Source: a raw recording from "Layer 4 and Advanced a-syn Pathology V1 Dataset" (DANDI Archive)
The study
Alpha-synuclein preformed fibrils, which seed Lewy-like aggregates, were injected into mouse primary visual cortex (V1), and neuronal calcium was imaged there in vivo. The collection follows layer 4 activity at 3-6 months after injection and, in another mouse line, activity at an advanced stage of pathology.

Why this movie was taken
It is one of many runs, spontaneous or with visual stimulation. This one, 6 months after injection, is labelled DG, read as drifting gratings; stimulus times are not stored. The file does not say whether this live Scnn1a-Cre:GCaMP8s mouse got fibrils or was a control. GCaMP8s, targeted mainly to layer 4 excitatory neurons, brightens when they fire; it does not label aggregates. Left: two-photon fluorescence, fixed contrast. Right: same field, dF/F above each pixel's 30th percentile in this clip, 0% (black) to +61% (white); fine speckle is noise, embossed edges are motion. Excerpt of raw frames 357-956 of 1500 (10 Hz), 4 averaged per frame: 150 frames 0.4 s apart, 0-59.6 s, so brief events are blurred. Frames were rigidly aligned and smoothed; bleaching was not corrected. Spatial scale not recorded; orientation may be rotated or mirrored.

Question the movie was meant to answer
What calcium activity, if any, do the labelled V1 neurons show during a visual stimulation run, where and when?

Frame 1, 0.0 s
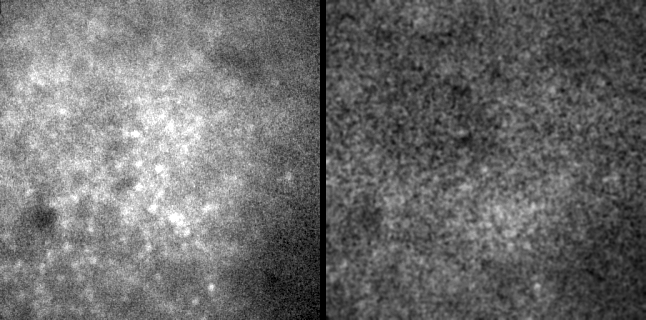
Layer 4 excitatory neurons of visual cortex, the main cortical target of visual input relayed by the thalamus, are being monitored here in a live mouse. Thalamic synapses and local recurrent excitation depolarise these cells while inhibitory interneurons limit their firing; each spike opens voltage-gated calcium channels, and the calcium that enters binds GCaMP8s and brightens it. In mouse V1, drifting gratings typically recruit subsets of cells according to orientation, direction and receptive-field position. The run asks whether such activity appears six months into a study of alpha-synuclein seeding, which in other work can disturb synapses and excitability; whether this animal carries aggregates is unknown.

At this moment the network appears broadly raised, with no single cell leading. GCaMP fluorescence is mostly a diffuse haze, probably intermingled dendrites and axons plus out-of-focus cells, with compact bright spots that may be somata or thick processes. Dark gaps probably mark blood vessels or unlabelled tissue. Resting brightness reflects expression and optical access as well as calcium, so bright spots need not be firing. dF/F averages about 20% across the field and is highest over and around the lower part of the brightest cluster, suggesting raised neuropil calcium, although slow drift or a focus change could contribute. No cell shows a strong, isolated transient.

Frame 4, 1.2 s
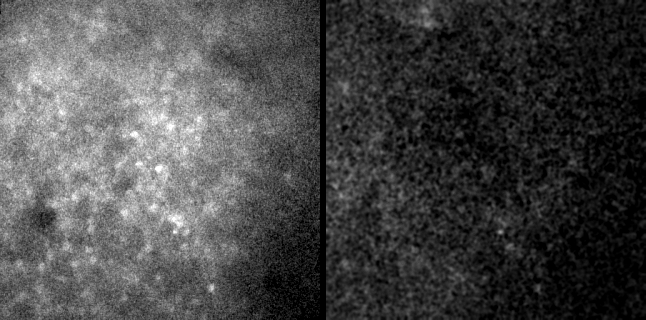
The layer 4 population is settling out of a shared active state. The diffuse GCaMP8s signal falls stepwise over 1.2 s, reaching near baseline first on the side around and beyond the brightest cluster, while the opposite side stays slightly raised. Bleaching would not normally act this fast, so the first frame probably caught the tail of a broad neuropil response. As synchronous input wanes, dendrites and axons pump out calcium and the sensor releases it. Grating offset, adaptation or the end of a spontaneous event could each cause this; a small focus shift could contribute.

Against this decline, a small patch at the field's upper edge brightens by 0.8 s and remains visible at 1.2 s, so the change is not uniform dimming. It probably reflects local firing or neuropil input. A few compact spots near the bright cluster also stay above baseline, perhaps cells or processes whose calcium is still clearing.

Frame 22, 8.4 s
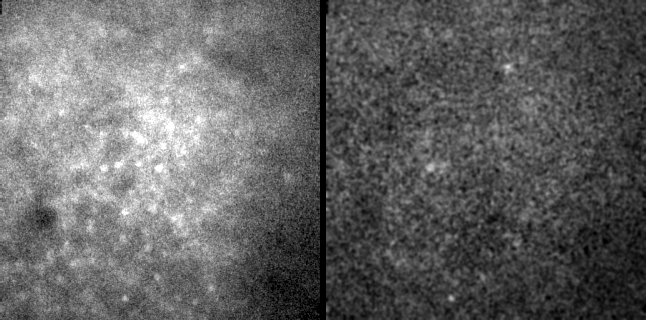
Small, separate sets of layer 4 cells or processes become active while the surrounding neuropil fluctuates more broadly. The patch at the upper edge fades by 2.4 s, so that response was brief. A compact site near the lower edge is raised in two bouts, at 1.6-2.4 s and again from 4.8 to 8.4 s; between them it merges with the background, which suggests separate episodes of firing. A short row of sites within the bright cluster is weakly raised at 2.8-3.2 s. From 4.8 s a site near the elongated dark gap toward the upper side brightens and stays above its surroundings, standing out even when the background is lowest, and is brightest at 8.4 s. By 7.2 s two neighbouring spots beside the bright cluster have lit up, and the stronger signal passes from one to the other by 8.4 s. Such sparse, staggered recruitment fits cells with different tuning or local inputs, but stimulus drive cannot be distinguished from spontaneous activity.

The whole field dips at 5.6-6.0 s and then rises almost evenly to a plateau at 8.0-8.4 s. Shared synaptic input could raise neuropil calcium, but the uniformity also fits a change in focus or blood absorption. This makes my earlier attribution of the opening decline to a neuropil response less secure.

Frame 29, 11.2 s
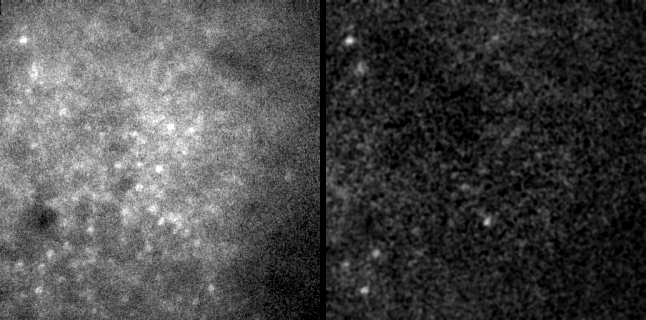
The layer 4 network hands activity from one small set of cells or processes to another. The sites active at 8.4 s are lost by 9.2 s; firing may have stopped, but the tissue is displaced and the image blurs between 8.4 and 9.6 s, which would also hide them. From 9.2 s a compact site near the field's corner brightens progressively, is strongest at 10.4-10.8 s and weakens by 11.2 s. This is the clearest transient so far, probably a burst or sustained firing in one cell. A neighbour joins it more weakly from 10.0 s. A site below the bright cluster follows, conspicuous by 10.0 s and peaking around 10.8 s. A few sites beyond the round dark gap, probably a vessel, stand out last. Staggered onsets suggest different tuning or local inputs more than one synchronous volley.

The surrounding signal drops across the field at 11.2 s while these spots persist, so their activity is separable from the shared background. Lower neuropil input could explain the drop. No resting spot dims as these sites rise, and the corner site climbs and falls gradually, so calcium explains them better than a changed focal plane. Movement of the animal at 8.4-9.6 s, if it brought arousal, could have helped recruit them.

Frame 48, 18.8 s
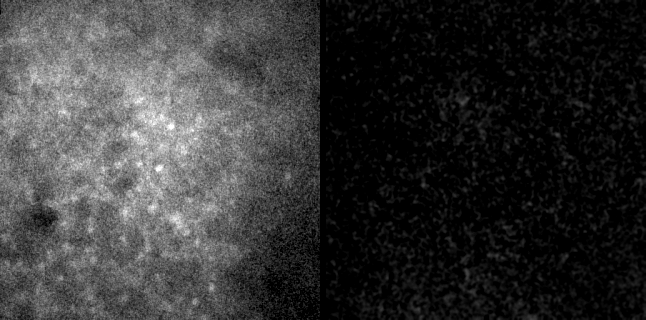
The layer 4 population falls into a lull after one last brief recruitment. At 11.6 s a pair of spots beside the bright cluster lights up and is gone by the next frames. The sites beyond the round dark gap and below the bright cluster lose their clear dF/F signal by 12.4 s, while the corner site is still visible at 12.8 s and almost gone by 13.6 s. This fits firing that has stopped, with pumps and exchangers removing calcium and GCaMP8s releasing it.

The shared background also sinks to its lowest around 13.6-14.0 s. It then recovers weakly, first toward the lower edge at 15.2 s and across most of the field by 16.4 s, before fading again by 17.6 s. A faint patch near the bright cluster at 18.8 s is too weak to call a response. Diffuse synaptic input could raise neuropil calcium this way, but no cell stands out, and the repeated field-wide swings probably include focus or blood-absorption changes. The lull could be a gap between stimuli, untuned gratings or low spontaneous drive; it does not by itself indicate pathology.

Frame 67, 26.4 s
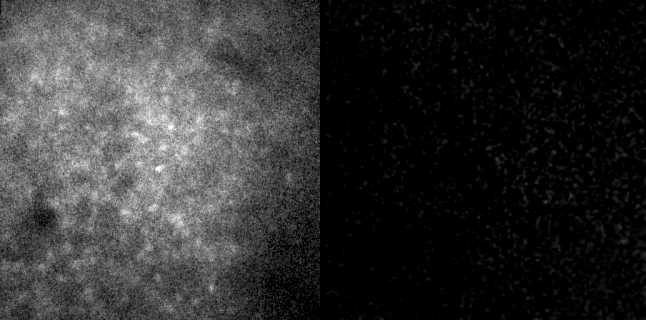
Layer 4 remains mostly in its lull, interrupted by one weak local response. The patch beside the bright cluster is strongest at 19.6 s, lingers faintly at 21.2 s and is gone by 22.0 s. I dismissed it as too weak at 18.8 s, but it was probably the start of this response. Its soft, broad shape suggests calcium entering a knot of dendrites and axons, or an out-of-focus cell, more than one sharply imaged soma. A few compact spots toward the lower edge also rise slightly near 20 s, too weakly to count as clear firing.

The shared background rises at 19.6 s, collapses by 22.0 s, rises again at 23.2-24.0 s and sinks to a floor at 26.0 s. The second rise brings only a weak signal at the lower-edge site that was active in the first 8 s. Peaks near 16.4, 19.6 and 23.2-24.0 s hint at a rhythm of about 4 s, perhaps repeated visual drive of the neuropil: in layer 2/3 of mouse V1, neuropil answers gratings more reliably than nearby somata (PMC5519560). Vascular or focus fluctuations could contribute.

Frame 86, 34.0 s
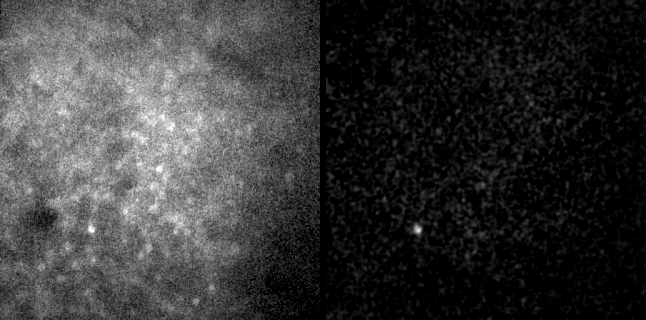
Layer 4 leaves its lull, first through a regional response, then through one cell near the lower edge, and finally through a brief strong burst in another. From 27.2 s a broad patch above the bright cluster rises beyond the shared background, peaking at 27.6-28.0 s; by 28.8 s it is weaker and more spread out, and by 30.4 s it is gone. Its soft outline suggests calcium in many dendrites and axons receiving common input, perhaps with out-of-focus somata. A compact site nearer the lower edge lights up at 28.4 s, is strongest at 29.2-29.6 s and stays raised until about 32 s, straight through the background dip at 30.0-30.4 s. That independence from the shared signal points to sustained or repeated firing in one cell or process.

By 34.0 s a compact site beside the round dark gap, barely visible at 33.6 s, lights up strongly while its neighbours barely change. Such a rapid, isolated rise fits a burst in one soma or thick process, with calcium entering faster than it is cleared.

Further background rises near 28 and 31.6 s strengthen the hint of a roughly 4 s rhythm. The patch at 27.6 s favours some neural contribution, but without stimulus times visual drive remains a guess.

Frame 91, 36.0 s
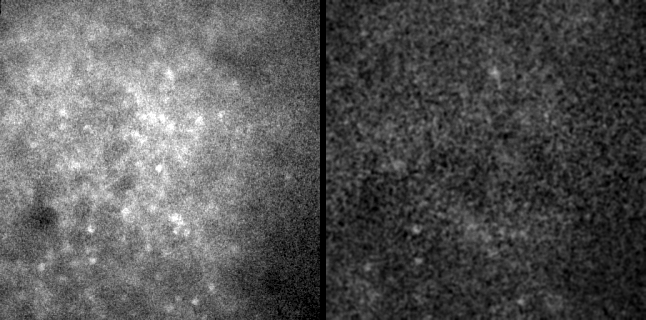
The strongly active layer 4 cell stops its burst just before the wider network brightens. Its GCaMP8s signal fades stepwise from 34.0 s to a small remnant at 34.8 s, as expected when firing slows and pumps and exchangers clear calcium. The background also falls, so part of this loss is shared. A weak patch below the bright cluster appears at 34.4 s and again at 35.2 s, probably modest local input or out-of-focus firing.

The background recovers at 35.2 s, first on the side away from the round dark gap, then jumps across the field at 36.0 s. Several compact sites and the patch below the cluster rise above it, and the former burst site is visible again. Shared excitation could recruit them together, and the timing loosely fits the roughly 4 s rhythm. The tissue stays in place and resting spots brighten only in proportion to their surroundings, so refocusing is an unlikely cause. In other work locomotion raises layer 4 responses during visual stimulation (PMC5030095), so arousal may contribute; changing blood absorption could add to the shared part.

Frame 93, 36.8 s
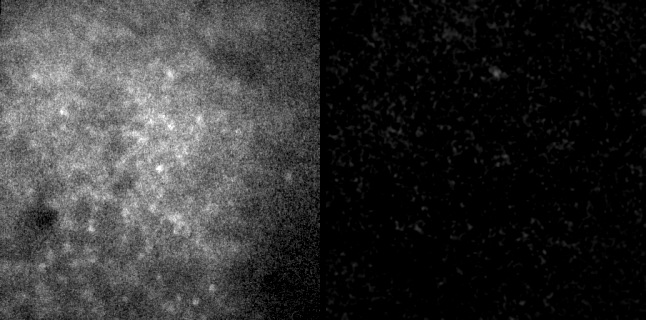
The brief field-wide rise in layer 4 collapses within 0.8 s, leaving one small site still active. The patch below the bright cluster is lost first, merging into the background by 36.4 s. The former burst site beside the round dark gap and a spot near the lower edge remain then, but barely register by 36.8 s. A compact site above the cluster, already raised at 36.0 s, stands out most at 36.4 s and stays visible as its surroundings fall to baseline. This probably reflects continued firing or slower calcium clearance in one soma or thick process.

GCaMP8s can decay this fast once spiking stops, so the end of shared excitation could explain the fall. The cluster and its spots dim together but keep their contrast against the haze, so the focal plane has not visibly changed; blood absorption could still contribute. A brief synchronous recruitment at 36.0 s therefore remains a reasonable reading.

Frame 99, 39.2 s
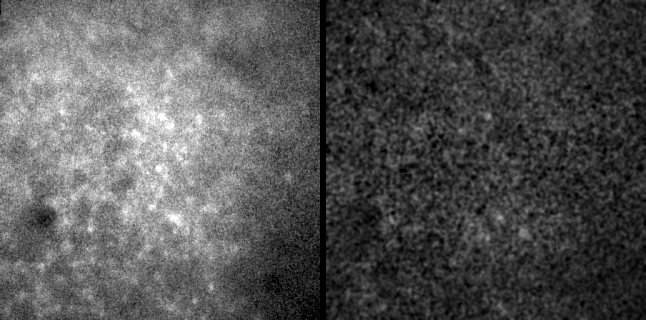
One layer 4 cell or thick process fires while the rest of the network falls silent. A compact site in the upper part of the bright cluster, barely visible at 37.6 s, is strongly raised at 38.0 s, weakens by 38.8 s and then holds about 15% above its surroundings through 39.2 s. The fast rise and slower fall fit a short burst followed by calcium clearance, probably with some further spikes. It stays bright at 38.4 s, when the background sinks to baseline, so neither shared input nor field-wide brightness can explain it. Strong tuned or local drive to one neuron probably does.

Weaker responses precede it: a soft patch near the upper edge from 37.2 to 38.0 s and another within the cluster, clearest at 37.2 s. The site above the cluster has faded by 37.2 s.

At 39.2 s the background rises across the field, with a few weak spots below the cluster. This timing again suits the roughly 4 s rhythm, but a smaller rise at 37.6 s does not, so shared visual drive remains unproven.

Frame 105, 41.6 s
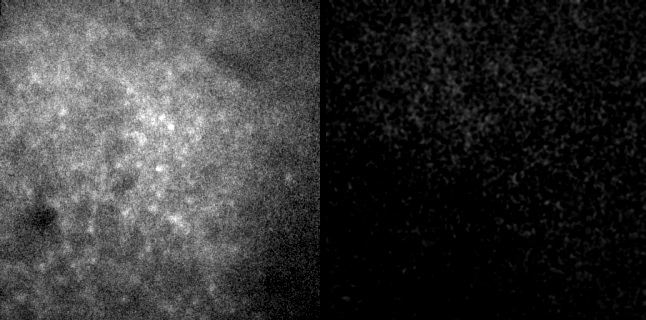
Layer 4 activity narrows to a few compact sites as the shared background subsides. The cell or process in the upper part of the bright cluster stays raised through 40.0 s even as the background collapses, and then fades slowly, so it probably kept firing or cleared calcium slowly. A site below the cluster strengthens by 39.6 s and also survives that dip. It is barely above background at 40.4 s but returns at 40.8 s. Renewed firing could explain this, although a slight tissue shift at 40.4 s may have hidden it for one frame. A spot on the opposite side of the cluster shows only at 41.2 s, too briefly to confirm a spike-driven response.

The background partly recovers from 40.4 to 41.2 s, then drops at 41.6 s, most completely toward the lower edge. Uneven neuropil input or tissue tilt could cause this. Such rapid swings mean that any 4 s stimulus rhythm can account for only part of the shared signal.

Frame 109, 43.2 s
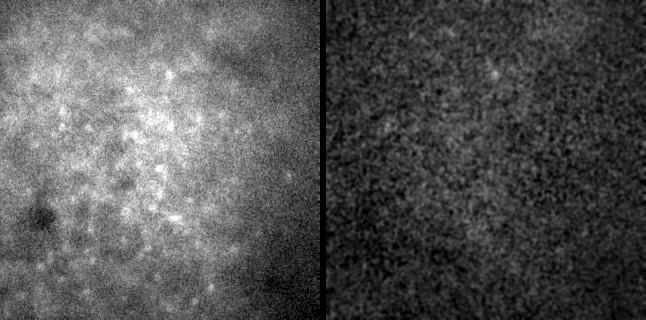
The layer 4 network drops into a brief, near-complete lull and then re-brightens as a whole, with one compact site emerging late. Shared GCaMP8s signal is already fading at 41.6 s, is almost gone by 42.0 s and reaches its floor at 42.4 s, with no cell holding out. It returns abruptly at 42.8 s, weakest toward the lower edge, and spreads across the field by 43.2 s. A volley of common input to dendrites and axons could produce this, and 43.2 s comes about 4 s after the rise at 39.2 s, as a repeated visual drive would predict.

At 43.2 s a compact site above the bright cluster rises beyond its surroundings, probably a burst in one soma or thick process. It lies where the site raised near 36 s did, so the same cell probably fired in both shared rises. Resting spots brighten no more than the haze around them and are, if anything, slightly softer, so tissue coming into focus is a poor explanation for the field-wide rise.

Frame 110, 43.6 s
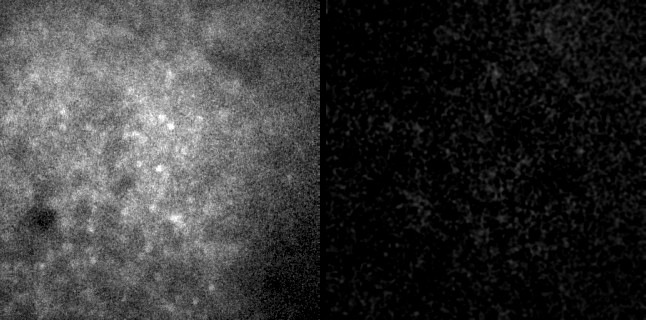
The shared layer 4 rise ends almost as soon as it formed: within 0.4 s, GCaMP8s signal falls to or below baseline across most of the field, leaving only a faint elevation toward the upper corner farthest from the round dark gap. The compact site above the bright cluster drops with it to a weak, slightly spread remnant. If that site did fire, the remnant is probably calcium still being pumped out and released by the sensor, with no sign of renewed firing.

GCaMP8s can decay quickly after a brief volley, so the end of common input could explain the fall. Resting spots dim in proportion to the haze and keep their contrast, which argues against a focus shift, though blood absorption could add to so widespread a loss. The rise lasted only about 0.8 s, shorter than a sustained grating response would usually be, so if a stimulus triggered it, the network answered the change more than the steady pattern.

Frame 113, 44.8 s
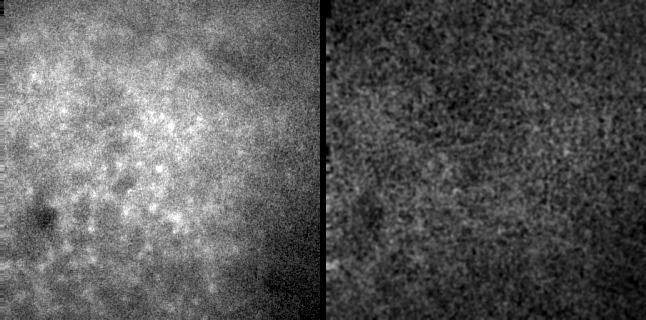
Layer 4 bottoms out and then brightens broadly again, without any one cell clearly leading. At 44.0 s the shared GCaMP8s signal reaches its floor, lowest on the side with the round dark gap, and the remnant above the bright cluster is gone. Whatever calcium remained there has cleared, with no renewed firing. The signal returns abruptly across the field at 44.4 s and strengthens by 44.8 s, while the dark gap and an area above the cluster lag behind and no compact site rises convincingly. Diffuse synaptic drive to dendrites and axons could produce this pattern.

The tissue is clearly displaced by 44.8 s and some cluster spots blur, so a changed focal plane probably contributes. The rise had begun before the largest displacement, however, so movement-related arousal, known to raise V1 activity in other work, is also plausible. Coming only about 1.6 s after the 43.2 s rise, it is better explained by such a change of state than by a 4 s stimulus rhythm.

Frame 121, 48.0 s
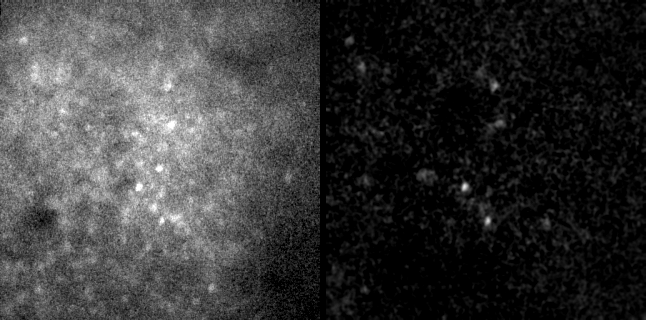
Layer 4 moves from diffuse, shared brightening to its richest set of discrete responses so far, and part of that set has fired together before. By 46.0 s a soft patch between the round dark gap and the bright cluster, and a broader one in the cluster's lower part, rise above the background, suggesting local input to dendrites and axons or out-of-focus firing. A compact site within the broader patch lights up at 46.4 s and is still raised at 48.0 s, so it probably fires repeatedly or for a sustained period. A second site nearby, faint at 46.8 s, is strong by 47.2 s, when weaker sites also begin to stand out above the cluster, in its upper part and toward the far upper corner. The corner site, its neighbour and the lower-cluster site lie where the 10-11 s group did, so the same subset of cells has probably been recruited again, as a repeated stimulus or a recurring brain state would do.

The background collapses at 48.0 s, yet these sites persist, which separates their calcium from the shared signal. The tissue is still displaced until about 46.8 s, but no resting spot fades as these appear, so refocusing explains them poorly. Displacement also came just before the 10-11 s group, so movement-related arousal could be the common trigger.

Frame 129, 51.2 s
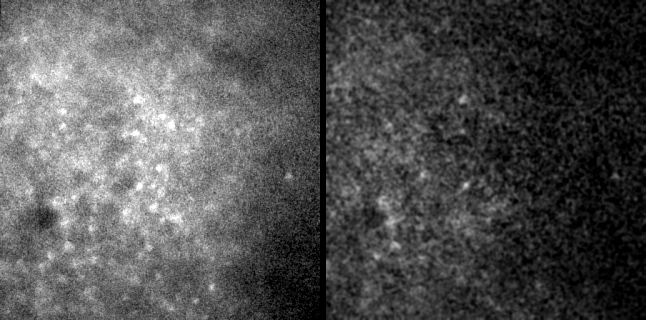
One layer 4 cell or thick process stays active while the rest of the set switches off and the network then brightens broadly. Of the two strongest sites, the one nearer the lower edge is already weaker at 48.4 s and nearly gone by 49.6 s, along with the weaker sites, as expected when firing stops and calcium is cleared. The other, nearer the cluster's centre, dims by 49.2 s but stays visible through the deep background floor at 49.6-50.0 s and again at 50.8 s. GCaMP8s normally decays faster than this, so intermittent firing probably maintains its calcium.

The shared signal returns first in the lower half at 50.0 s, then across most of the field by 50.8 s, strongest around the round dark gap and weakest on the opposite side. By 51.2 s, small sites beside that gap and one in the upper cluster stand out. Common input or arousal could recruit them, but resting spots there also sharpen and the gap's edge is embossed, so tissue motion probably contributes.

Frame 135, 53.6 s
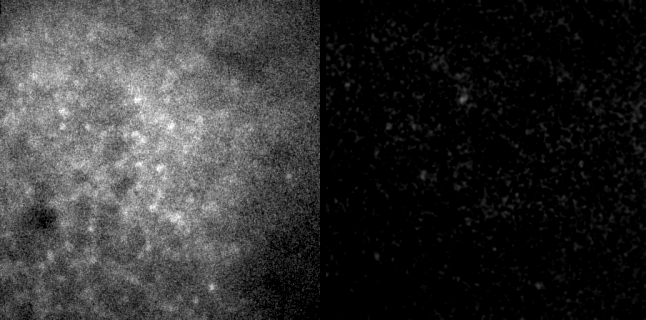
Several layer 4 cells or processes fire briefly together, then the network runs down while one upper-cluster site outlasts the rest. At 51.6 s, compact sites beside and below the round dark gap, between it and the bright cluster, and within the cluster stand out as the shared signal begins to fall. The sites beside the gap and near the cluster's centre, the latter probably the long-active cell, are largely lost by 52.0 s, while those below and midway fade more gradually. This staggered loss suggests that their firing stopped at different times.

The upper-cluster site stays visible through 53.6 s, probably sustained by intermittent spikes, so motion alone is a weaker explanation for it than I implied at 51.2 s. A soft patch above it rises briefly at 53.2 s, perhaps local neuropil input, and a site to the side of the cluster begins to show weakly at the same time. The background declines gradually until then but collapses by 53.6 s. Resting spots dim with it but keep their contrast, so waning input or blood absorption explains this better than a focus change.

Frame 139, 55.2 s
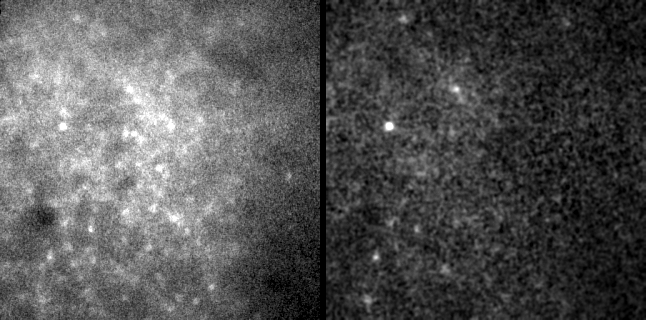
One layer 4 cell or thick process to the side of the bright cluster fires strongly as the wider network re-brightens. It is modestly raised from 54.0 to 54.8 s, then jumps by 55.2 s to the strongest response here, at least 40% above its surroundings, while the resting spot next to it changes little. That contrast favours a spike burst, with calcium entering faster than it is cleared, over refocusing.

The long-active upper-cluster site fades by 54.4 s as its firing presumably stops. A distinct site just above it appears faintly at 54.8 s and brightens by 55.2 s, so activity seems to pass between neighbours. Two sites beyond the round dark gap and one near the upper edge also rise clearly by 55.2 s. Resting spots brighten no more than the haze, so focus is unlikely to explain these.

The background returns unevenly: toward the upper side at 54.0 s, falling at 54.4 s, then lower down at 54.8 s and field-wide at 55.2 s. That is about 4 s after the 51.2 s rise, as repeated visual drive would predict, though stimulus timing is still unknown.

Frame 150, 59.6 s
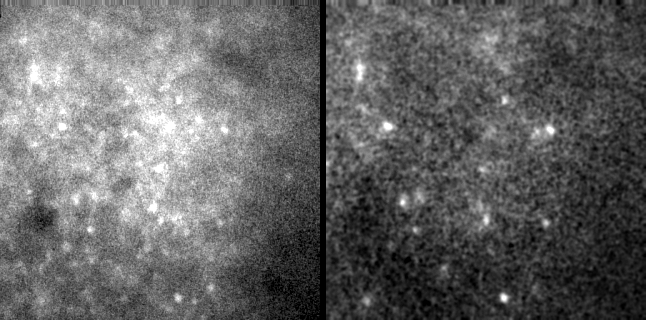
Layer 4 sustains activity in one cell or process through another network-wide dip, then shows its most widespread set of compact responses. The strong site beside the bright cluster survives the background dip at 57.2-57.6 s at a lower level and then holds about 30% above its surroundings to 59.6 s, probably because repeated spikes balance calcium clearance. The site above the cluster is lost by 57.6 s, while those below the round dark gap stay raised to 57.2 s before fading, consistent with separately timed inputs; the lower of them recovers by 59.6 s. The shared signal rebounds abruptly at 58.0 s.

By 59.6 s, sites near the upper side, beyond the cluster, beside the gap and near the lower edge light up together. The lower-edge site climbs from 58.8 s, and a soft patch preceded the site beyond the cluster from 58.0 s, which favours real recruitment there. The tissue shifts markedly at 59.2-59.6 s, but no resting spot is lost as the new ones appear, so a changed focal plane alone is unlikely. Arousal accompanying the movement, or grating drive, could contribute; the clip ends without separating either from spontaneous activity, or revealing pathology.

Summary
Layer 4 excitatory neurons receive thalamic and recurrent input; spikes admit calcium, which brightens GCaMP8s until pumps clear it and the sensor releases it. Here a broad, fluctuating shared signal, probably neuropil plus some focus or blood-absorption change, was overlaid by sparse responses from compact sites, probably somata or thick processes. The shared signal fell from 0 to 1.2 s, then single sites fired in turn, most clearly a group including a corner site and one below the bright cluster at 10-11 s. A lull from 12.4 to about 27 s was broken only by weak responses near 19.6 and 23.2 s. Isolated activity returned at 28.4-32 s near the lower edge and in bursts at 34.0 and 38.0 s. From 46 s recruitment became richer: several sites, including members of the 10-11 s group, stayed active at 48.0 s despite a background collapse, one apparently until 51.6 s, and another site fired strongly from 55.2 s. The most widespread set appeared at 59.6 s, during marked tissue displacement.

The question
Partly answered. Labelled V1 cells or processes do show sparse, staggered calcium activity. The best evidence is at 10.4-10.8 s (corner and lower cluster), 28.4-32 s (lower edge), 34.0 s (beside the round dark gap), 38.0-38.8 s (upper cluster), 46.4-48.0 s (lower cluster) and 55.2-57.6 s (beside the cluster), because these sites rise while their neighbours barely change, or outlast a background collapse. The broad rises at 36.0 and 43.2 s came without visible displacement or sharpening of resting spots; that at 59.6 s came with displacement, but no resting spot was lost. Some of the shared signal is probably stimulus-linked: about 18% of its variance follows a 4.0 s period, which the three other grating-labelled runs examined also show, one of them weakly, while two spontaneous runs do not. Which individual responses were visually driven cannot be decided without stimulus times. Nothing here reveals tuning, aggregates or an effect of fibrils.

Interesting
First, part of one group of cells fired twice. The corner site, its neighbour and the lower-cluster site, active at 10-11 s, were recruited again about 37 s later, the closest match between separated moments in the clip. A repeated grating direction or a recurring brain state could do this. Both episodes followed tissue displacement (8.4-9.6 and 44.8-46.8 s), and locomotion raises layer 4 responses during visual stimulation (PMC5030095), so arousal is a strong rival. I am fairly sure of the recurrence, unsure of its cause; stimulus order plus pupil and running records would decide.

Second, some sites stay raised for seconds through background dips, notably the lower-edge site from 28.4 s and the lower-cluster site from 46.4 s. This suggests repeated firing, through tuned drive or heightened excitability; fibril-seeded mice showed raised spontaneous activity in layer 2/3 of somatosensory cortex (PMC8643497). I am fairly sure of the persistence, but less sure that it is one cell's spiking. Full-rate traces with neuropil subtraction, then targeted recording, would test it; comparing fibril and control mice would show whether pathology matters.

Third, the 4 s period in the shared signal, with peaks near 16, 20, 24, 28, 36, 40, 43, 51 and 55 s. Neuropil in layer 2/3 of mouse V1 follows gratings reliably (PMC5519560), so visual drive is the likeliest cause. Gratings can also change apparent fluorescence through blood absorption (PMC12119086), and stray screen light is possible. Confidence that it is stimulus-linked is moderate; stimulus times and a calcium-insensitive label would separate these.

